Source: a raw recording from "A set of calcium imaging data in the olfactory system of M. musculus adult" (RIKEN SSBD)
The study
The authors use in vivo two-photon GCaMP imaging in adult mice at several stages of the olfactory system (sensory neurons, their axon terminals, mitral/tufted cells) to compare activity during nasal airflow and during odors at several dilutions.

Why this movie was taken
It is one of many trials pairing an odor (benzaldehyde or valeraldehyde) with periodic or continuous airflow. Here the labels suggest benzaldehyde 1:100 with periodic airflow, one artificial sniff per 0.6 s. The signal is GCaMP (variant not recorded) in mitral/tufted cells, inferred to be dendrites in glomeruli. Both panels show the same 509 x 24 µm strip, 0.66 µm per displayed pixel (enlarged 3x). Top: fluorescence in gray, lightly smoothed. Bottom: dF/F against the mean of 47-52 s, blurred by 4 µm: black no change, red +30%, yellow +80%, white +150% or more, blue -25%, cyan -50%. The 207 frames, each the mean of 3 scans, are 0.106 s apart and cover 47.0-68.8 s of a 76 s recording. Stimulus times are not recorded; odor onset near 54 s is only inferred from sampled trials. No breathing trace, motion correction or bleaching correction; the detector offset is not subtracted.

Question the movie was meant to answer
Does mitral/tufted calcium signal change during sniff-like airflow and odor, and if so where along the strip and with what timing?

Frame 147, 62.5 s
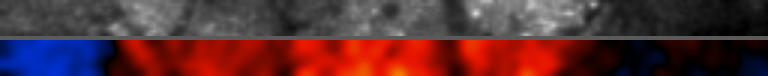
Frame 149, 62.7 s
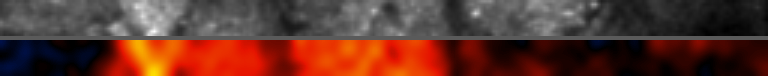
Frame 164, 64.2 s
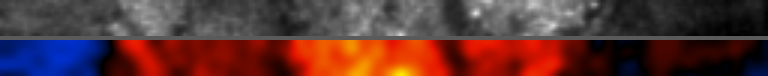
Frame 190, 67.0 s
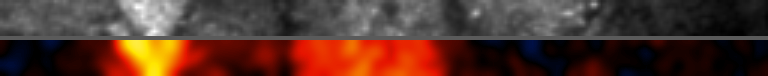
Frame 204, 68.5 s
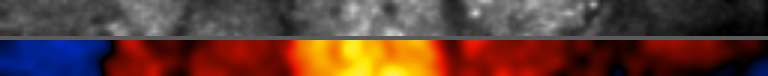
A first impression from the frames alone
Middle tufts reverse sniff phase through a collapse in amplitude, not a gradual slide. Seen: the middle fires with the inner end through all strong bursts. Around 63-64 s its swing shrinks to a few percent on a raised plateau with an extra small peak at 63.7 s. It then grows in the opposite phase, reaching about 67% at 68.5 s when the inner end is low. A single input with growing delay would keep its amplitude while its peak moved. Cancellation and re-emergence suggest two components half a cycle apart whose balance changes. From other work, tufted and mitral cells can prefer different sniff phases. Inference: calcium in this glomerulus may pass from an early, perhaps tufted-dominated component to a late, perhaps mitral-dominated one, or an early inhibitory component may grow. The repeat trial reportedly shows no switch, so state or focal plane may matter.

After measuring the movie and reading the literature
A glomerulus flips sniff timing through near silence
After an odor pulse, the sniff-locked calcium rhythm of one smell-processing unit in a mouse brain faded to almost nothing and grew back peaking half a sniff later, but this happened in only one of two matching trials and its cause is unknown.

Before the claim, its limits. The reversal is one event in 1 of 2 matching trials. Movie 28, same field and odor, keeps its early phase. No labelled cells, axon-terminal movie of this field, airflow trace or focus channel exists here, so cause cannot be tested.

The glomeruli in this strip pulse once per artificial sniff. During benzaldehyde the middle one pulses with the inner-end glomerulus (+2 deg). The odor response stops near 60.5 s and odor-driven swings drop. The middle's remaining in-phase swing then shrinks from 0.047, crosses zero near 64.1 s and grows to 0.049 in antiphase. Bootstrap intervals on the two sides are far from zero and opposite in sign. The reference keeps its timing, and the flip is the same on the movie's own clock, with other references and with other gammas. A constant-amplitude slide lasting 0.6 s or longer would have kept at least half of the swing. Three-scan averaging does not produce such a null, lateral motion is too small, and texture is stable from 61.6 to 67.4 s. An axial shift is unlikely, not excluded.

Early-phase fluorescence falls while late-phase fluorescence rises, with flat minima and a slightly rising mean. This favours an added late excitation or disinhibition over growing inhibition alone. I read it as two opposed influences changing balance, at about 50%. The evidence for two sources is weak. A two-template fit is no better than one template with free delay and amplitude, and it finds no overlap. A twice-per-sniff component at the null is suggestive, but it was present before the null and is not the largest of the off-frequency values.

The switch is uniform across the glomerulus. The tufted-to-mitral reading is untested: published work offers diverging phases and, against it, little timing difference under artificial inhalation. Changed sensory input is a serious rival, because mitral/tufted calcium tends to follow glutamate input.

Of six regions, two reverse late after odor in the main trial, the second weakly (third glomerulus), and none cleanly in movie 28. The after-odor plateau of the middle is higher in the main trial (0.30 against 0.21); a link is speculation from two trials.

The nearest opened paper, PMC7378796, covers phase preference and odor-evoked phase shifts. What may be new is the after-odor half-cycle reversal through near silence. The likely source paper was not readable, so it may already plot this trace. The observation is solid for one trial; the mechanism is open.

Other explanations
1. Growing early-phase inhibition alone, about 15%. For: early-time F falls. Against: late-time F rises and the mean rises 0.291 to 0.314 with flat minima. Inhibition with rebound is not excluded.
2. Altered sensory input (odor washout, receptor adaptation, airflow response) inherited by mitral/tufted cells, about 25%; it may also be the source of explanation 1's components. For: PMC8059884 finds MT calcium follows glutamate input. Against: same odor label in movie 28 gives no flip. Untestable here.
3. Single input with growing delay at constant amplitude, <3%: excluded by amplitude and simulation. A single input whose amplitude also dips to zero and whose delay jumps fits as well as two templates.
4. Axial focus change or crosstalk, about 5%. Against: texture correlation 61.6 to 67.4 s is 0.97; lateral shift at most 0.3 displayed px; early-minus-late images look like gain on the structure, shift terms at most 0.12 px; right glomerulus's swing falls while the middle's late swing rises. No focus channel. Going against: texture differs from before odor (0.79), as it does during the odor response.
5. Averaging, aliasing, display, saturation, <2%: 3-scan averaging leaves a constant 0.04 signal at a constant 0.038, no duplicated frames, gamma does not matter, saturation at most 4% of middle pixels in any frame.

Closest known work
Nearest opened: PMC7378796 (passages): diverging sniff-phase preference of mitral and tufted cells, odor-evoked phase shift in putative mitral cells. Same: early and late phases, phase change with odor. Left as new: a half-cycle reversal through near-zero amplitude, after odor, in one glomerulus at fixed artificial rhythm, seen once.
PMC6597857 (opened, passages): multiphasic components per inhalation in MT cells, little mitral/tufted difference; no reversal over sniffs in passages read.
PMC8059884 (opened, passages): glutamate input to MT dendrites adapts, facilitates or is suppressed over inhalations and calcium follows; no half-cycle reversal in passages read.
PMC3610170 (opened, passages): apparent offset responses from sniff bursts; here rhythm is steady.
Iwata 2017: not available, not opened.

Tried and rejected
Rejected: constant-amplitude delay; lateral motion, crosstalk, saturation, averaging, duplicated frames, gamma and choice of reference. Separate early and late pixels were not seen at about 2 um sampling. The two-template fit could not separate components. 'Return to pre-odor phase' fails for the middle glomerulus (pre-odor +6 deg) and fits the third only in the main trial: in movie 28 its pre-odor phase was early (-14 deg), correcting my first draft.

